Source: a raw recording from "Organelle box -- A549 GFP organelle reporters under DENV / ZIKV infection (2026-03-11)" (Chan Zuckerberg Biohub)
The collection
Live A549 human lung adenocarcinoma cells, each well carrying one GFP-tagged organelle marker, imaged in 3D every 6 h on a spinning-disk confocal as two uninfected replicate wells, a dengue-infected well and a Zika-infected well. Nobody chose this field for what it shows, so it may be uneventful.

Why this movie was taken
It is one of nine dengue fields (well C1) with this marker. Left: GFP-tagged MAP1LC3B, a marker for autophagosomes, as a maximum projection that may not span the cells' whole depth (gamma 0.7; brightest parts can saturate). Right: label-free phase of the same field, one plane. 0.353 µm per pixel. Only 4 frames, at 0, 6, 12 and 18 h after the first; filming began a few hours after virus was added, dose not given. No channel shows which cells are infected. Cells can move, divide or detach unseen between frames. Bleaching, drift and focus are uncorrected. Contrast is fixed across the companion Zika and uninfected movies; fields of one well may overlap and are not independent replicates.

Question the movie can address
Do the level and distribution of the GFP signal, and the cells' number and shape, change over 18 h in the dengue-infected well, and how does this compare with the uninfected and Zika wells?

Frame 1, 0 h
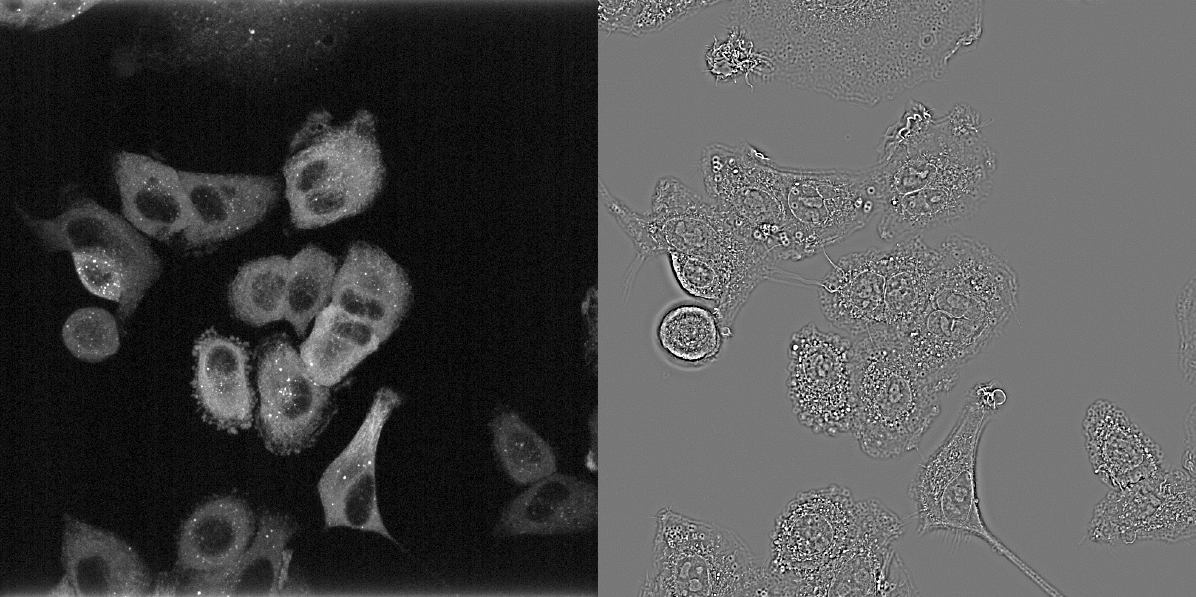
These A549 lung carcinoma cells carry GFP-tagged LC3B, a small protein with two pools. Soluble LC3B-I is spread through the cell, while lipid-conjugated LC3B-II sits on autophagosome membranes and gathers into puncta until lysosomes degrade or recycle it. The number of puncta therefore reflects formation minus clearance and is not a measure of flux. In other work, dengue virus, which replicates on remodelled ER, induces autophagy and lipophagy in several cell types, and can later impair clearance. The movie asks whether LC3B and cell health shift over 18 h.

At this point, a few hours after virus addition, most cells look to be at low autophagic activity: LC3B is mainly diffuse in the cytoplasm and dimmer in nuclei, with a few to a few dozen puncta, often near the nucleus. Cells already differ. One small, compact cell pressed against a larger neighbour is bright and dense with puncta, perhaps stressed, while adjoining cells have few. One rounded cell lacks a clear nuclear shadow, so it may be in mitosis, though early detachment or death is possible. Another has a knobbly, blebbed margin, yet most cells remain spread in loose islands. None of this identifies infected cells, and such variety could equally precede any viral effect.

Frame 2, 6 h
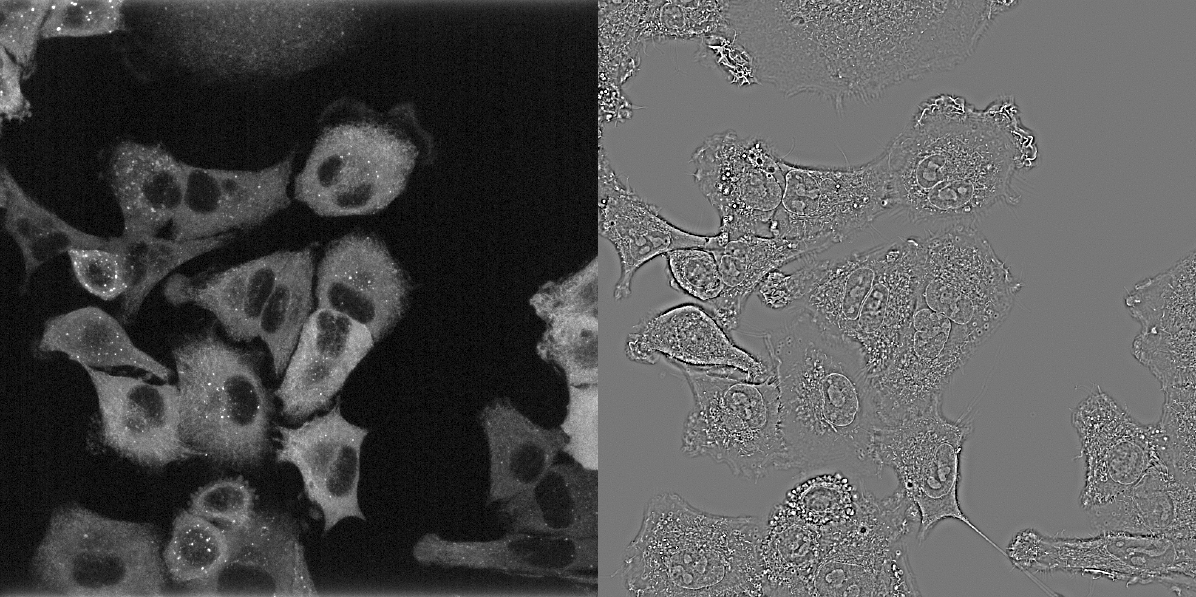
Over these 6 h the already attached cells spread out and others move in, so cell cover rises from about 28% to 42% of the field, with no sign of a population-wide autophagic response: LC3B puncta per unit of cell area do not rise. The blebbed cell appears to have flattened, with a smoother margin and a clear nuclear shadow, so its earlier knobbly edge was probably reversible cortical activity rather than dying. An elongated, still thick cell now lies where the rounded one was. It has probably re-spread, although unseen division or exchange of cells is possible. The spindle-shaped cell has drawn into a compact, angular form.

LC3B stays mostly diffuse, and puncta change cell by cell. One cell of the upper pair now carries about three times as many distinct puncta as before, while its immediate neighbour is unchanged, suggesting more autophagosome formation or slower clearance there. The compact cell keeps its dense puncta, so that state has lasted without visible death. At the lower edge, two small, punctate cells sit where one was evident, perhaps daughters. Infection could contribute, but so could ordinary stress or cell-cycle differences.

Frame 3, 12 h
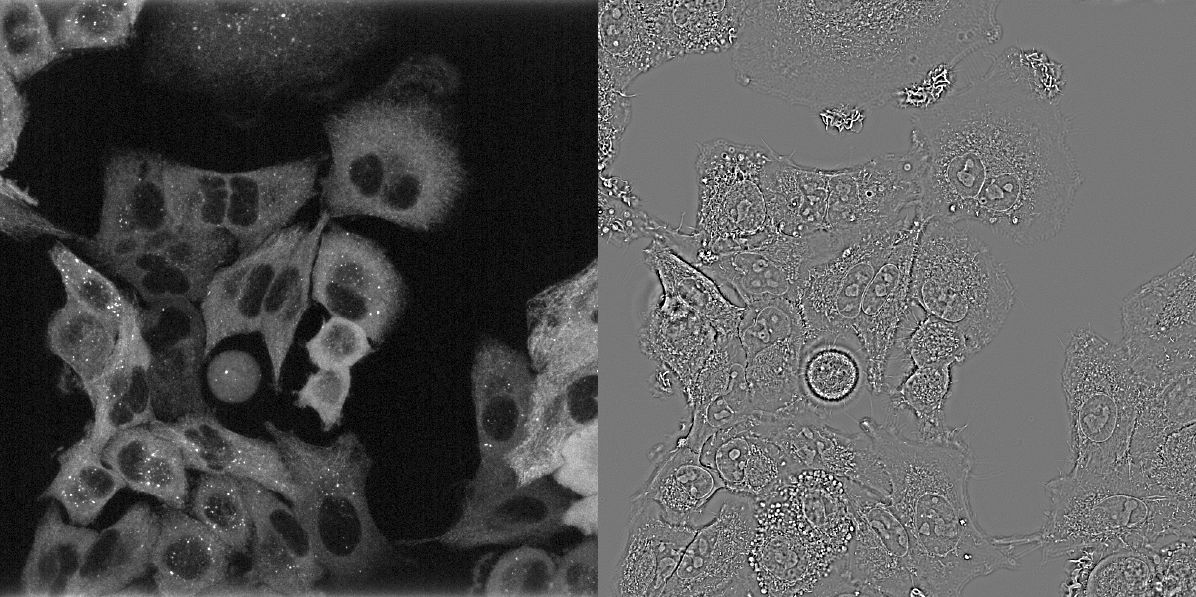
The population is still growing and crowding together, now covering about half the field, with no sign of widespread virus-induced death. Where one bright, elongated cell lay at 6 h, two small, joined, equally bright cells now sit with only faint nuclear shadows. They are probably daughters of a recent division. Nearby, a smooth sphere with even LC3B, very few puncta and no nuclear shadow is most likely in mitosis, when LC3 puncta fall in other cells (PMC5129964), though early death cannot be excluded. In the upper pair, one cell now shows two full-sized nuclei with no visible boundary between them, where one large nucleus lay before. Its nucleus may have divided without the cell separating. The broad binucleate upper cell has spread by about half and its mean LC3B signal has dropped by nearly a third, as thinning would predict without loss of protein.

Puncta remain uneven, and their density over the whole field has not risen. The compact punctate cell has stretched into a narrow shape and is still punctate. Several lower-island cells hold clustered puncta near their nuclei, and the huge flat cell at the top shows more distinct puncta than before. The upper-pair cell that was rich in puncta at 6 h now has few, so that accumulation was reversible. Lower cells packed with refractile droplets, possibly lipid, were already present at 6 h. Crowding or nutrient stress could explain the punctate cells as well as infection.

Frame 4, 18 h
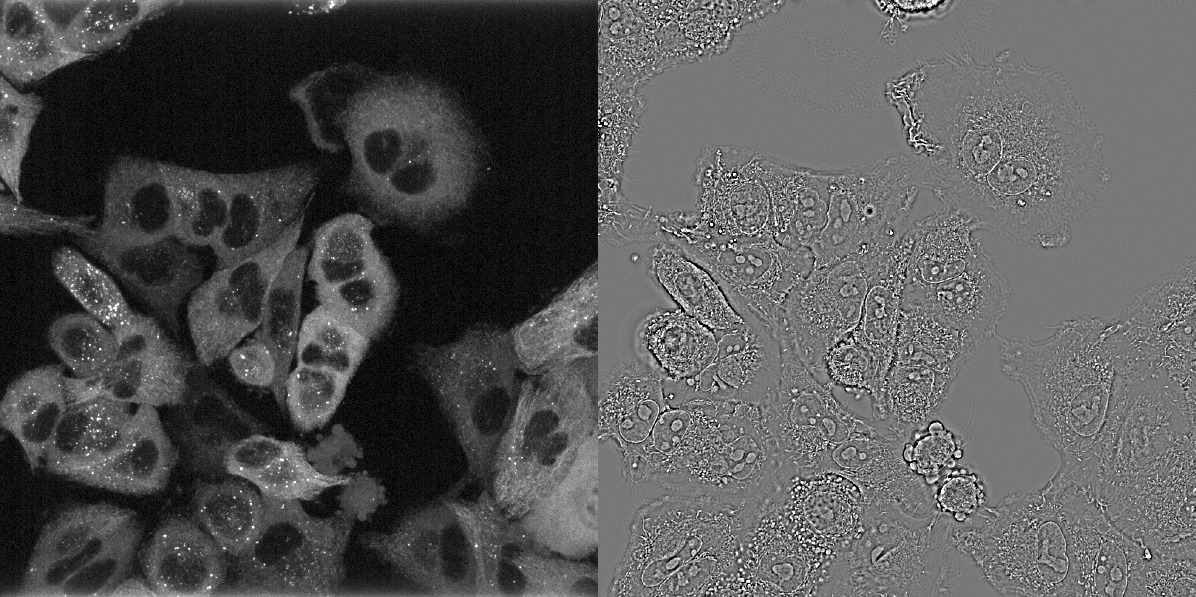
LC3B puncta brighten and become denser in the left and lower clusters, while cell cover hardly changes. Bright puncta per unit of cell area rise by about two thirds from 12 h, but faint ones barely change, and the total is close to its 0 h level, so this is a partial shift within some cells. The narrow cell at the left is probably the compact, punctate cell present since 0 h. It has rounded up lengthwise and holds more bright puncta, from faster formation or slower clearance, although thickening also stacks them in projection. Upper cells stay mostly diffuse.

The bright pair from 12 h has flattened and regained distinct puncta. One cell has a sharp nuclear shadow, and the dimmer, puncta-filled round zone beside it is probably organelle-packed cytoplasm. This supports the idea of daughters re-entering interphase. Their upper neighbour now shows two nuclei where one was clear. The sphere is gone. A smaller, rounded, punctate cell lies in its place, possibly a daughter, though shrinkage would also fit.

At the lower island's edge, two adjoining, equal-sized, blebbing cells hold equally dim, even LC3B with almost no puncta. They are probably daughters finishing division, because a similar pair in another field of this well sits where a single cell lay 6 h earlier, and spread cells without debris occupy the place 6 h later. Apoptosis is still possible. The huge flat cell at the top has gone, leaving faint fibres that converge on a thick, punctate rounded edge at the border, so it has probably retracted, for division or through stress. Puncta-rich cells also occur in the uninfected wells, so nothing here points specifically to dengue.

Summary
These A549 cells hold LC3B as a soluble pool and as a lipid-conjugated pool on autophagosomes, where it forms puncta until lysosomes clear it. Puncta number reflects the balance of formation and clearance. At 0 h the cells sat in loose islands with mostly diffuse LC3B and few puncta, except in one compact cell, which probably stayed punctate throughout and became the narrow cell of 12 and 18 h. By 6 h a blebbed cell had probably flattened, and one upper-pair cell carried many puncta. That cell had few by 12 h, so its accumulation was reversible. By 12 h the islands had filled in, a bright elongated cell had probably divided, and a smooth sphere was probably in mitosis. At 18 h the bright daughters had spread, bright puncta were denser in the left and lower clusters, and upper cells stayed largely diffuse. Two blebbing, dim cells were probably finishing division, and a huge flat cell had probably retracted. Overall, the population grew until 12 h and autophagosome load varied cell by cell.

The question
The movie and its companions answer this partly. Cell cover here rose from 28% to 52% by 12 h, then stalled at 53%. Three uninfected fields from two wells went from 38–40% to 56–57% and then 69–73%. A second dengue field ended at 64%, after 60% at 12 h, and one Zika field slipped from 51% to 49%. The infected wells may therefore expand less late on, without mass death, but the fields are few and seeding or cell movement could also differ. Loss of the huge flat cell explains part of the stall here.

Mean LC3B signal over the cells was unchanged here, steady or slightly up in the uninfected fields, and about 12–15% lower in the second dengue field and the Zika field. Puncta per 1000 µm² began and ended near 21 here. They fell slightly in the uninfected fields (19–24 to 17–19), fell in the second dengue field (22 to 16), and went from 24 to 21 with Zika. Only the bright puncta rose here between 12 and 18 h, and the second dengue field rose much less. No consistent dengue effect on LC3B emerges. In other work on A549 cells, LC3-II increased and its degradation appeared impaired at 36 and 48 h after dengue infection (PMC8540618), so this movie may end too early. Infected cells are unmarked, and thickness and bleaching are uncorrected.

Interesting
1. The upper, broad cell keeps two nuclei in all four frames. Its outline grew by about half while its mean LC3B signal fell by about a third, so their product hardly changed: it probably thinned without losing protein. Two other cells show two nuclei later where one was clear before, so failed cytokinesis may recur here, although overlap is possible. I am confident of the binucleate state but not its origin. Frequent imaging with nuclear and membrane markers would test it.

2. The bright cell of 0 and 6 h is followed by two similarly bright cells at 12 and 18 h, and brightness does not track puncta. Reporter level probably passes to daughters, so brightness may reflect lineage more than autophagy. I am moderately confident. Lineage tracking with endogenous LC3B immunoblots, with and without bafilomycin, would separate expression from flux.

3. Cells packed with refractile droplets recur in the lower island, and some also contain puncta. A similar droplet-rich, punctate cell sits in an uninfected well, so the state does not need virus. The droplets could be lipid that lipophagy consumes, or vacuoles. I have low confidence in any viral link. A lipid dye, LAMP1 and dengue NS3 staining, in infected and uninfected wells, would test it.

